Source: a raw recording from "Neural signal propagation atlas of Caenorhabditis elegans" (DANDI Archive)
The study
The authors activate single head neurons one at a time with light in immobilized, awake C. elegans while imaging calcium across the head, to measure how activity passes between neurons and compare this with the anatomical wiring.

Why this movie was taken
It is one of many recordings collected for the atlas, not chosen for what it shows. The worm is a young adult, wild-type background (AML462), with nuclear GCaMP6s (brighter when calcium rises) and the light-activated actuator GUR-3/PRDX-2 throughout its neurons. Small spots are neuronal nuclei; much larger blobs are probably not neurons. Left: fluorescence. Right: change from the first 7 s, orange up, blue down, saturating at ±78%, each frame averaged with the one before. The clip runs 0 to 58.99 s, 119 frames, 2 volumes/s. A two-photon pulse is aimed at an unidentified neuron from 7.4 to 7.9 s (38% from left, 27% from top of each panel). A drawn ring marks the aim from 3 s before, red during the pulse; it is still drawn in the last frame. Each frame is a maximum projection of about 25 planes, so depth is lost. Motion and bleaching are uncorrected: movement gives paired orange and blue edges, and a flash only during the pulse can be artefact. Scale not recorded; the view may be rotated or mirrored.

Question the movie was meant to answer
Does calcium change in the targeted neuron or in other neurons around the pulse, and if so where, when and in which direction?

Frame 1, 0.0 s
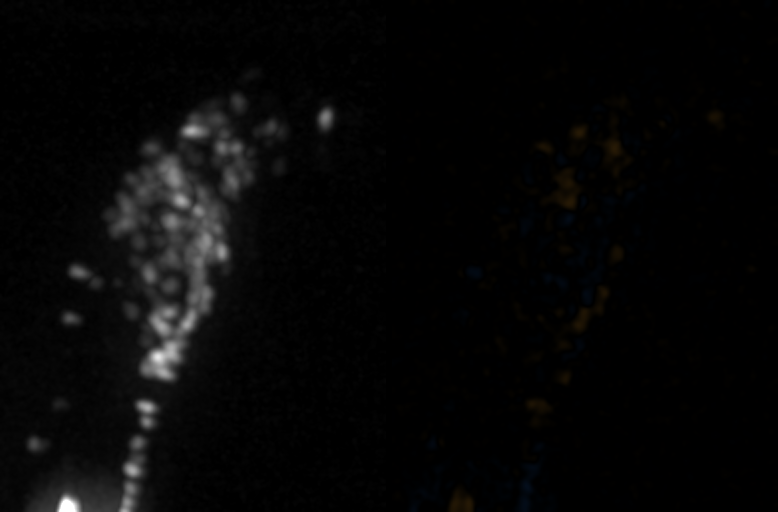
The worm's head ganglia surround the nerve ring, where neurons exchange signals through chemical synapses, gap junctions and diffusing neuropeptides. Nuclear GCaMP6s marks each neuron as a spot whose brightness follows nuclear calcium, a slowed readout of voltage-driven calcium entry; the unlabelled neurites between nuclei are where the signalling takes place. The crowded nuclei are the head ganglia, and the single-file chain leading away is probably the start of the ventral nerve cord, with the compact clump at its head perhaps the retrovesicular ganglion. The very bright blob beside the chain is probably not neuronal.

The experiment will excite one neuron through GUR-3/PRDX-2, a light-sensitive receptor system that should depolarize it and raise its calcium. Partners could then rise if excited, fall if inhibited, or stay unchanged if the coupling is weak or silent.

For now the network is at its unstimulated baseline. Resting brightness differs between nuclei, which may reflect expression and depth as much as activity. Weak patches above and below the early mean are scattered through the ganglia and along the cord, with no strongly active group; they fit modest spontaneous activity in an awake animal, small movements, or both, and this frame helps define the reference itself.

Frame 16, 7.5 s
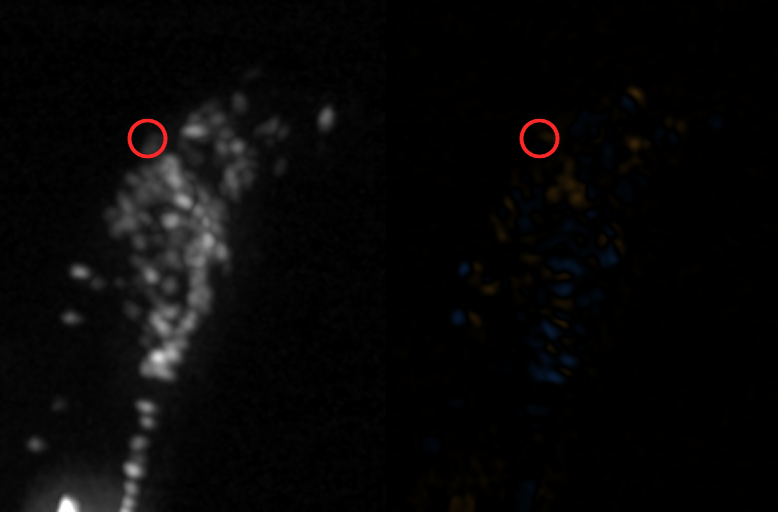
The network stays near its resting state for several seconds, then the head tissue twitches just before the pulse. From 1 to 6.5 s most nuclei vary by no more than about 10% of their resting level, so no large spontaneous calcium transient precedes stimulation. A nucleus on the ganglion's margin opposite the aim is already creeping up by 6 s, a reminder that slow changes can occur without light.

At 7.0 s the rear of the ganglion and the isolated nuclei beside it are displaced while the front stays still, and most of this has reversed by 7.5 s; the paired gains and losses still drawn then are largely its trace. That is probably a brief muscle-driven twitch. Because it shows in the sweep before the one in which the pulse is marked, light is an unlikely cause.

The aim takes in one dim nucleus at the ganglion's margin, which does not brighten. At 7.5 s a faint gain appears beside it, on its inner side, where there was little signal before. Only about 0.1 s into the pulse, GUR-3/PRDX-2 signalling and nuclear calcium have had little time to build, so this is more likely fluorescence excited directly by the two-photon beam, and it may mark where the beam lands. A cluster deeper in the ganglion is modestly brighter, but it was also bright at 0 s, so fluctuation or movement explains it better than synaptic relay.

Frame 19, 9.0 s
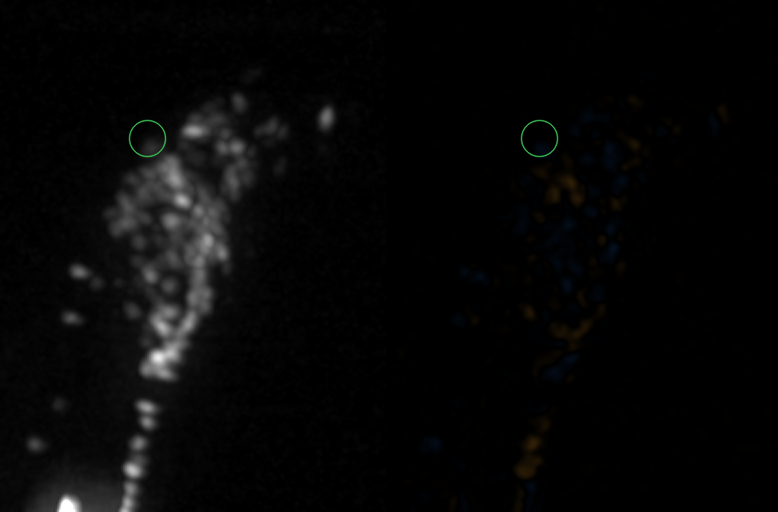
The aimed-at site does not build a lasting calcium response in the first second after the light ends. The faint gain beside the dim nucleus weakens at 8.0 s and has returned to its resting level by 8.5 to 9.0 s. A gain confined to the pulse is better explained by fluorescence excited directly by the beam than by GUR-3/PRDX-2 signalling, because a calcium rise strong enough to register in the nucleus would usually outlast the light. The dim nucleus itself dips slightly at 8.5 and 9.0 s. Weak activation, or a slow rise still to come, remains possible.

The head has settled from its earlier twitch. The modestly brighter group deeper in the ganglion persists, but it preceded any plausible relay. From 8.5 s, several ventral cord nuclei and some at the rear of the ganglion brighten slightly. The cord is not displaced, and it rose just as much around 3 s, before any light, so this is within its ordinary variation between depth sweeps and is not evidence of motor-neuron recruitment.

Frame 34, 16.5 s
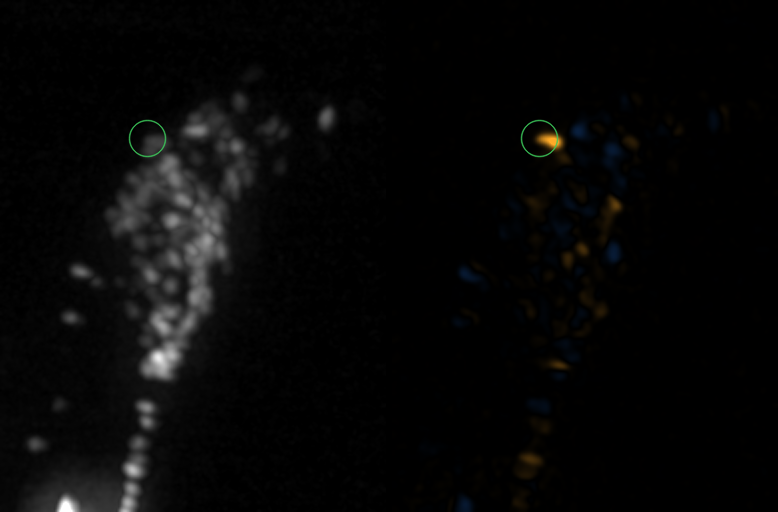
The targeted neuron now mounts a delayed, strong calcium rise, the slow response the last note left open. The responder is not the dim nucleus visible at rest, which stays near its resting brightness, but a neuron almost dark at rest that overlaps its inner side, at the spot that flashed during the pulse. It starts to brighten at about 10.0 to 10.5 s, is plain by 11.5 s and peaks near 15.5 s, when the signal at its centre is about five times the resting level. The surrounding tissue shifts by only a tiny fraction of a nucleus meanwhile, so sideways movement cannot supply this gain.

Starting more than 2 s after the light ended, this cannot be stray light. Slow GUR-3/PRDX-2 signalling, probably through light-generated hydrogen peroxide, followed by depolarization, calcium entry and its spread into the nucleus, would explain the lag. In the pharyngeal neuron I2, light sensing needs both GUR-3 and PRDX-2 (PMC9521893). Delayed network feedback is possible but less direct.

A round nucleus midway back in the ganglion starts to brighten at about 14 s, after the target, and is roughly 20% up by 16 s; it could be a downstream partner. The brighter nucleus on the opposite margin is a poor candidate, because it was already rising before the pulse. One isolated nucleus outside the ganglion dims gradually from about 10 s while also shifting slightly, so displacement is as likely as inhibition.

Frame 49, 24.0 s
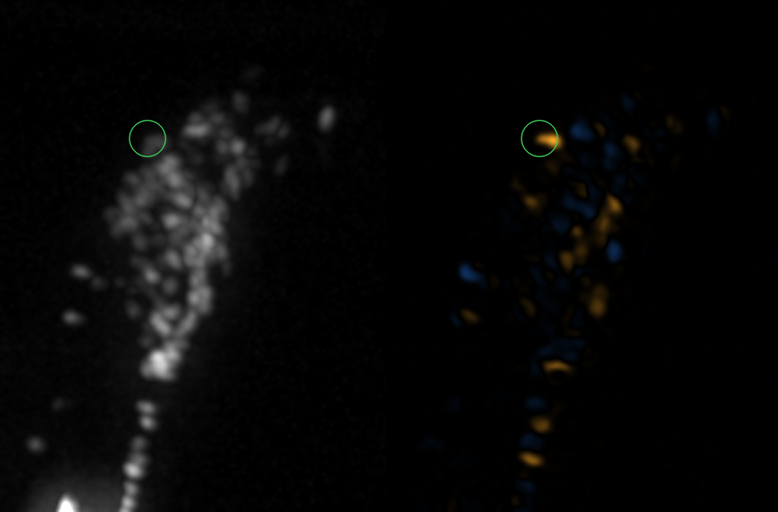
The targeted neuron passes its peak and stays strongly raised, its signal only slightly lower by 24 s, about 16 s after the light ended. In C. elegans touch neurons, cytosolic GCaMP6s signals fall with a time constant of about 8 s (PMC10542313), so indicator decay alone should have lost more by now. Continued calcium entry is therefore likely, sustained by persistent GUR-3/PRDX-2 signalling, the neuron's own depolarization or recurrent input.

Other nuclei now change more than at any earlier time. The round nucleus midway back in the ganglion climbs to about 50% above rest, a pair near the opposite margin to about 25 to 45%, and a patch toward the rear of that margin brightens more weakly from about 17 s. All lag the target by several seconds, which fits slow downstream recruitment. The ganglion has hardly moved sideways, so in-plane displacement does not explain them. A small change in depth could, because neighbouring nuclei dim over the same seconds, and spontaneous activity is possible too. The strongest of these losses, on the opposite margin just behind the brightening pair, began before the pulse and so is not clean evidence of inhibition.

One nucleus near the front of the ventral cord rises by about 40% and holds, while those beside it stay level or dim. The cord has not slid along the body, so this could be calcium in one cell or a change in its depth. The isolated nucleus dims further as it shifts slightly, so inhibition there remains unproven.

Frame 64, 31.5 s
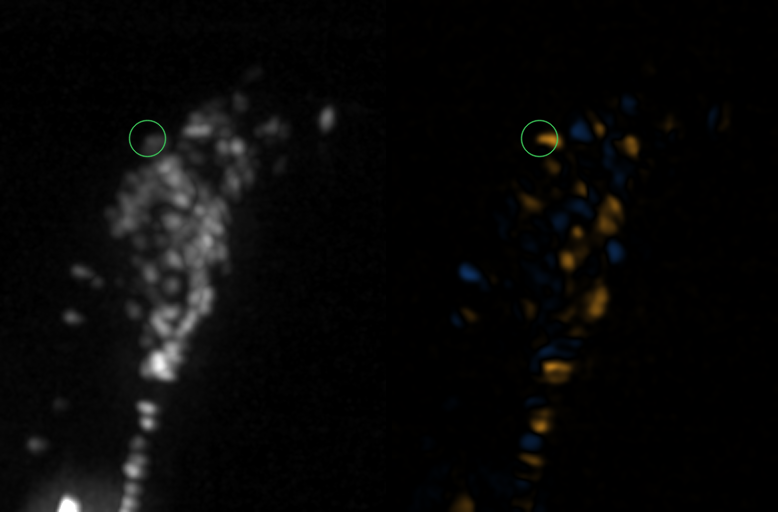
The targeted neuron begins a slow recovery, its signal down by roughly a fifth from the strongest seconds of its response by about 30 s, some 22 s after the light ended. It is still far above rest, so calcium entry is probably shutting off slowly rather than stopping. The frames cannot separate lingering GUR-3/PRDX-2 signalling from the cell's own depolarization or recurrent input.

No new neuron clearly joins. The round nucleus midway back in the ganglion and the pair near the opposite margin reach their highest levels at about 25 to 31 s, roughly 10 to 15 s after the target's peak, and the rear patch also holds. The dimmer nucleus behind the pair is at its lowest over the same seconds. A slow network response led by the target would look like this, with followers that smooth and delay its signal. So might a slow change in the depth of the ganglion, which would brighten some nuclei and dim their neighbours; the typical nucleus has moved sideways by only about a fiftieth of its width, so in-plane displacement is not the cause.

The raised cord nucleus stays up while its neighbours remain level or dim. The isolated nucleus stays dim without dimming further, so inhibition remains unproven.

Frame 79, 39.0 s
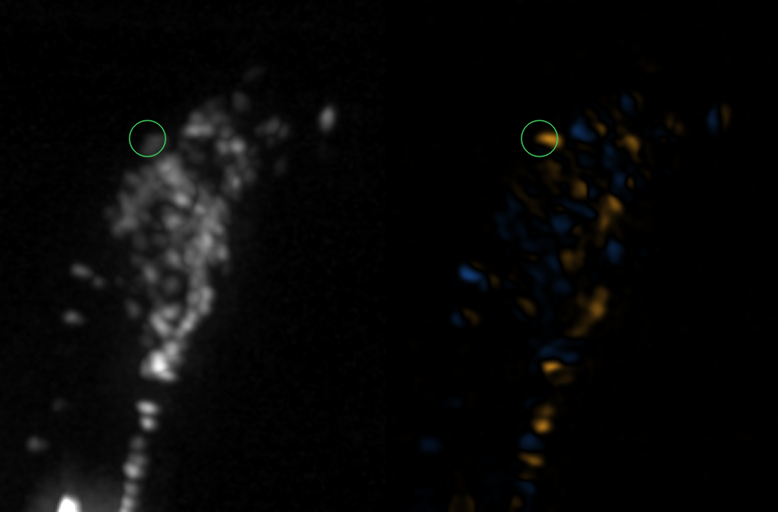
The targeted neuron continues its slow recovery but is still well above rest about 31 s after the light ended. Its signal has fallen to about three quarters of what it was in the strongest seconds of the response, a gradual decline that fits calcium entry waning faster than the cell could reset at once. Whether GUR-3/PRDX-2 signalling, the neuron's own depolarization or recurrent input provides the remainder is not visible.

At 33.5 to 34 s the target and the rear patch weaken briefly and recover within a second, and the cord dims too. Nuclear GCaMP6s could hardly fall and return so fast in unrelated cells, and the head does not move sideways then, so this is probably a difference in how one or two depth sweeps sampled the tissue.

No further neuron is clearly recruited. The round nucleus midway back in the ganglion and the pair near the opposite margin pass their highest levels and start to decline, still well above rest. By 39 s the isolated nuclei on both sides have begun to shift in a common direction while the ganglion remains almost still. The dim isolated nucleus is among them, which further weakens the case for inhibition.

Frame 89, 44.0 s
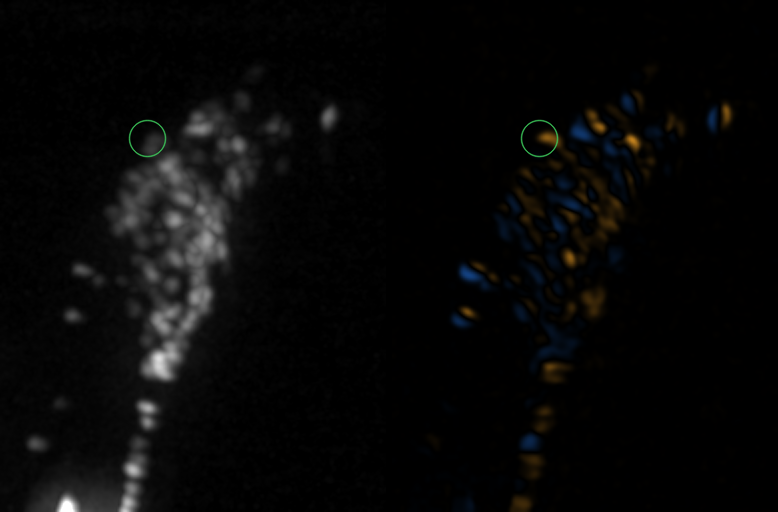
The targeted neuron's calcium keeps easing, to about two thirds of its strongest level by 40 to 44 s, about 36 s after the light ended. Its gain becomes weaker and narrower by 44 s, in line with the decline already under way rather than a sudden change. Calcium entry is falling behind clearance.

Meanwhile the head begins to bend. From about 40 s, fine paired gains and losses spread through the ganglion, and the pairs on isolated nuclei on both sides strengthen in a common direction, while the ventral cord barely moves. This is tissue displacement, probably from slow muscle activity or passive settling, rather than network-wide activation. Because the target's gain shrinks as the shift grows, displacement does not explain its calcium rise.

The nuclei that rose after the target are also coming down: the round one midway back in the ganglion and the pair near the opposite margin have lost part of their gain. Calcium recovering in these cells, or the tissue changing depth, could each do this. The nucleus on the opposite margin shows a larger gain and loss only because it is shifting; followed as it moves, its brightness is steady.

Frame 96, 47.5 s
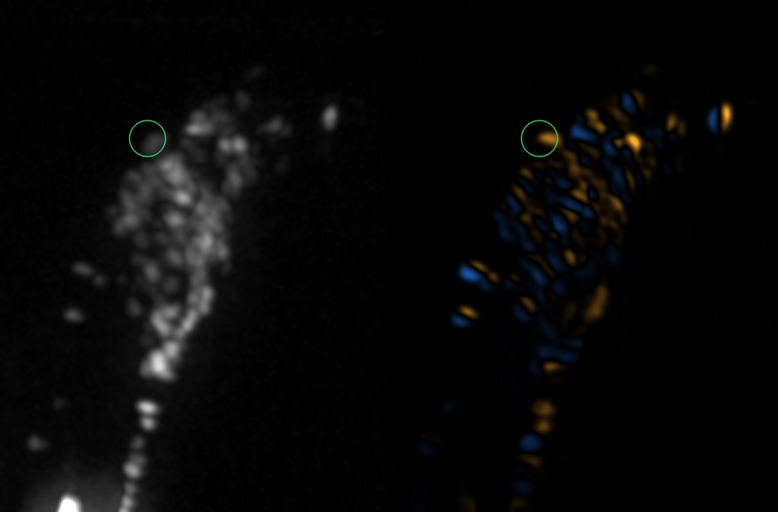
The targeted neuron is still raised nearly 40 s after the light ended, at roughly two thirds of its strongest level. Its gain drops at 46.5 to 47.0 s and is back by 47.5 s, too fast to be calcium leaving and re-entering the nucleus. The slow decline seen before this has not clearly gone further, but the moving head now makes small changes hard to read.

The rear patch drops and returns in the same frames, and the ganglion and cord as a whole also dim slightly at 46.5 s. A shared dip this brief is better explained by those depth sweeps catching the tissue differently than by cells switching off and on together, so it says nothing about coupling between the target and the patch.

The round nucleus midway back in the ganglion has lost about half its earlier gain and the pair near the opposite margin most of theirs, so the nuclei that followed the target are returning toward rest. The nucleus on the opposite margin looks brighter, but followed through its displacement it is unchanged, and the isolated nuclei on both sides continue to shift. No new responder appears.

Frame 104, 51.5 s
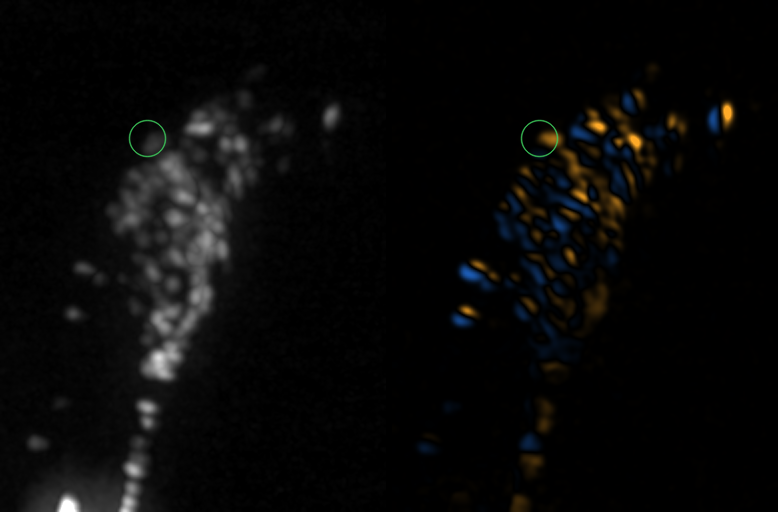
The targeted neuron remains raised almost 44 s after the light ended, but below its strongest level. Its gain is strong at 48.0 and 50.0 s and a little weaker by 51.5 s. Part of this is now displacement: the tissue here has shifted by a noticeable fraction of a nucleus, carrying the dim nucleus that overlaps the target toward the target's resting place. The gain can therefore no longer be read as calcium alone, and a slow recovery could be hidden beneath it.

The rear patch again varies from moment to moment: strong and extended at 48.0 s, fainter at 49.0 to 49.5 s, back at 50.0 s and softer afterward. Those quick returns fit small differences between depth sweeps better than a neuron repeatedly switching on and off, so they are weak evidence for recruitment.

The round nucleus midway back in the ganglion and the pair near the opposite margin are now only modestly above rest. Cord nuclei flicker while one keeps a lasting loss, yet the cord itself moves far less than the head, so the head is bending on a nearly still cord rather than the body sliding. No wave of motor-neuron activity is evident.

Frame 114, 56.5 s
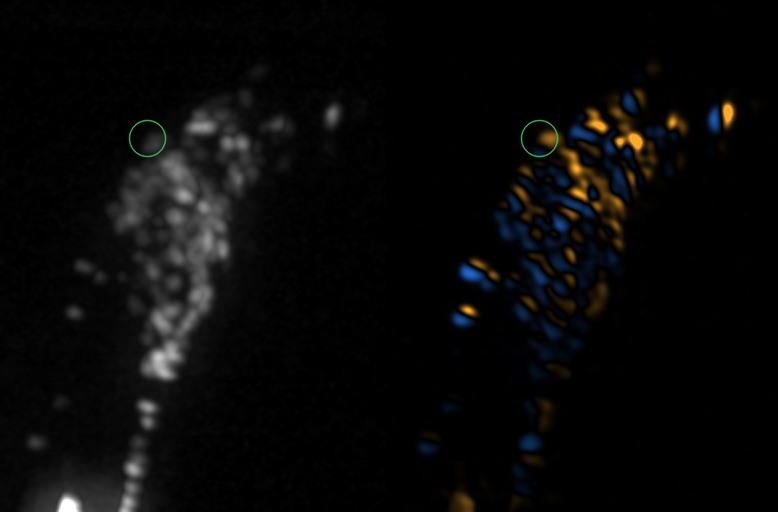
The targeted neuron is probably still raised almost 49 s after the light ended, its gain varying only slightly from moment to moment, but displacement now supplies part of that gain. A faint loss lies along the lower edge of the dim nucleus that overlaps the target, as expected when that nucleus is carried toward the target's resting place. A steady gain is therefore not evidence that calcium is being held steady.

Movement explains most other changes. The head bends farther while the cord stays nearly still, and gains deeper in the ganglion and on the margin opposite the target strengthen together as nuclei move into new places. The nucleus on that margin, followed as it moves, has not brightened. The rearmost cord nuclei lose their gain at 54.0 s, regain it by 55.0 s and lose it again at 56.5 s, and the large, probably non-neuronal blob beside them flickers as it has throughout; such rapid reversals fit differences between depth sweeps better than motor-neuron activity. The rear patch persists weakly, so downstream recruitment there remains undemonstrated.

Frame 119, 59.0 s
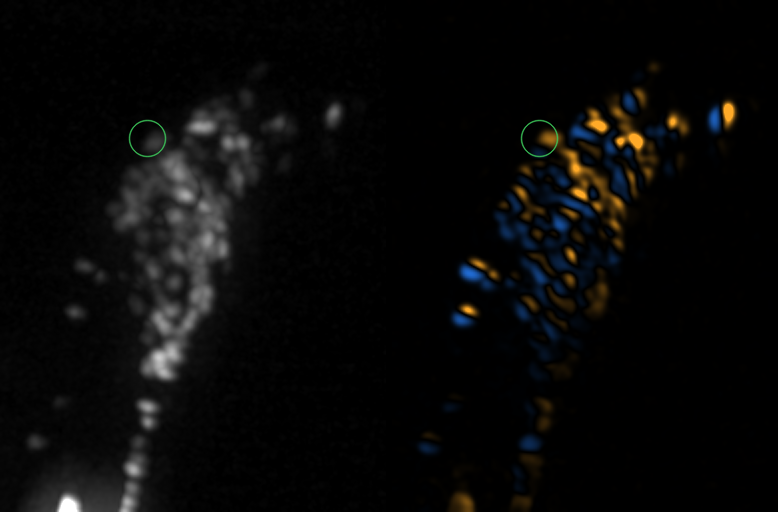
The targeted neuron ends the recording probably still somewhat above rest, about 51 s after the light stopped. Its gain on the ganglion side looks steady from 56.5 to 59.0 s, but the faint loss at the lower edge and the shift of the surrounding tissue show that held displacement supplies part of it, so how far calcium has recovered cannot be read here. The slow decline before the head moved suggests that calcium was already recovering. The rise beginning seconds after the pulse, at the spot that flashed during it, remains the clear response.

No other neuron shows a new response. The round nucleus midway back in the ganglion and the pair near the opposite margin, which rose after the target, are now within about 10% of rest even though the head is at its greatest displacement. In-plane movement therefore did not produce their earlier rise, though a slow change in depth still might have. Paired edges hold their pattern through the ganglion, the rear patch stays weak, and the large, probably non-neuronal blob flickers between frames as before. Downstream excitation is thus suggested by timing but not demonstrated; inhibition is not demonstrated either.

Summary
Head neurons signal through synapses, gap junctions and neuropeptides; nuclear GCaMP6s reports a slowed version of their calcium. Light on GUR-3/PRDX-2 should depolarize the target and perhaps its partners. Before the pulse the network showed only weak fluctuations, and a brief twitch displaced the rear of the head at 7.0 s. During the pulse a faint flash appeared beside a dim nucleus on the ganglion's margin and was gone by 8.5 to 9.0 s. From about 10.0 s a neuron almost dark at rest brightened at that same spot, peaking near 15.5 s at about five times the resting signal there, while the dim nucleus overlapping it stayed level. It then declined slowly, to about three quarters of its strongest level by 35 to 39 s and two thirds by 40 to 44 s.

Several nuclei deeper in the ganglion rose by about 35 to 55% after the target, were highest at about 25 to 31 s and returned most of the way to rest by the end. From about 40 s the head bent while the ventral cord stayed nearly still, so late changes say less about calcium.

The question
For the targeted neuron, yes. Its calcium rises, starting about 2 to 3 s after the pulse ends. The 10.0 to 16.5 s frames are the best evidence: the gain is several-fold, the tissue barely moves, and it sits where the beam produced its flash. This is one trial, but in two other recordings of the dataset, aimed at URXL and ASHL, the target likewise begins to rise about 1 to 2 s after the pulse and stays raised for tens of seconds. That makes a light-evoked response likely. The final level is uncertain because displacement contributes after about 45 s.

For other neurons, possibly. A round nucleus midway back in the ganglion and a pair near the margin opposite the target rise 3 to 6 s after it. Sideways movement cannot explain them, but a slow change in depth or spontaneous activity can. The opposite-margin nucleus nearer the front was rising before the pulse, and the dimming nuclei either began before it or shifted, so inhibition is not shown.

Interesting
1. The target's response begins late and takes tens of seconds to fall, slower than the roughly 8 s time constant reported for cytosolic GCaMP6s in touch neurons (PMC10542313). It could reflect lingering GUR-3/PRDX-2 signalling, slow intrinsic depolarization or recurrent input. I am confident of the calcium rise, and less so of what prolongs it. Repeated pulses, actuator-lacking controls and mutants blocking synaptic or peptide release would help separate these.

2. The deeper nuclei follow the target by several seconds and peak 10 to 15 s after it, as slow synaptic or peptide signalling might produce. Neighbouring nuclei dim at the same time, so a slow change in depth is a real alternative; my confidence in recruitment is low to moderate. Tracking each nucleus in the full volumes beside a calcium-insensitive marker, over repeated trials, would test this.

3. The immobilized head bends late: by 58.5 s the typical nucleus has moved by about a sixth of its width, and isolated ones by nearly half, while the cord scarcely moves. Weak muscle contraction or passive settling could cause it. I am confident of displacement, but unsure of its cause. Imaging muscle calcium and comparing trials without light would show whether stimulation matters.

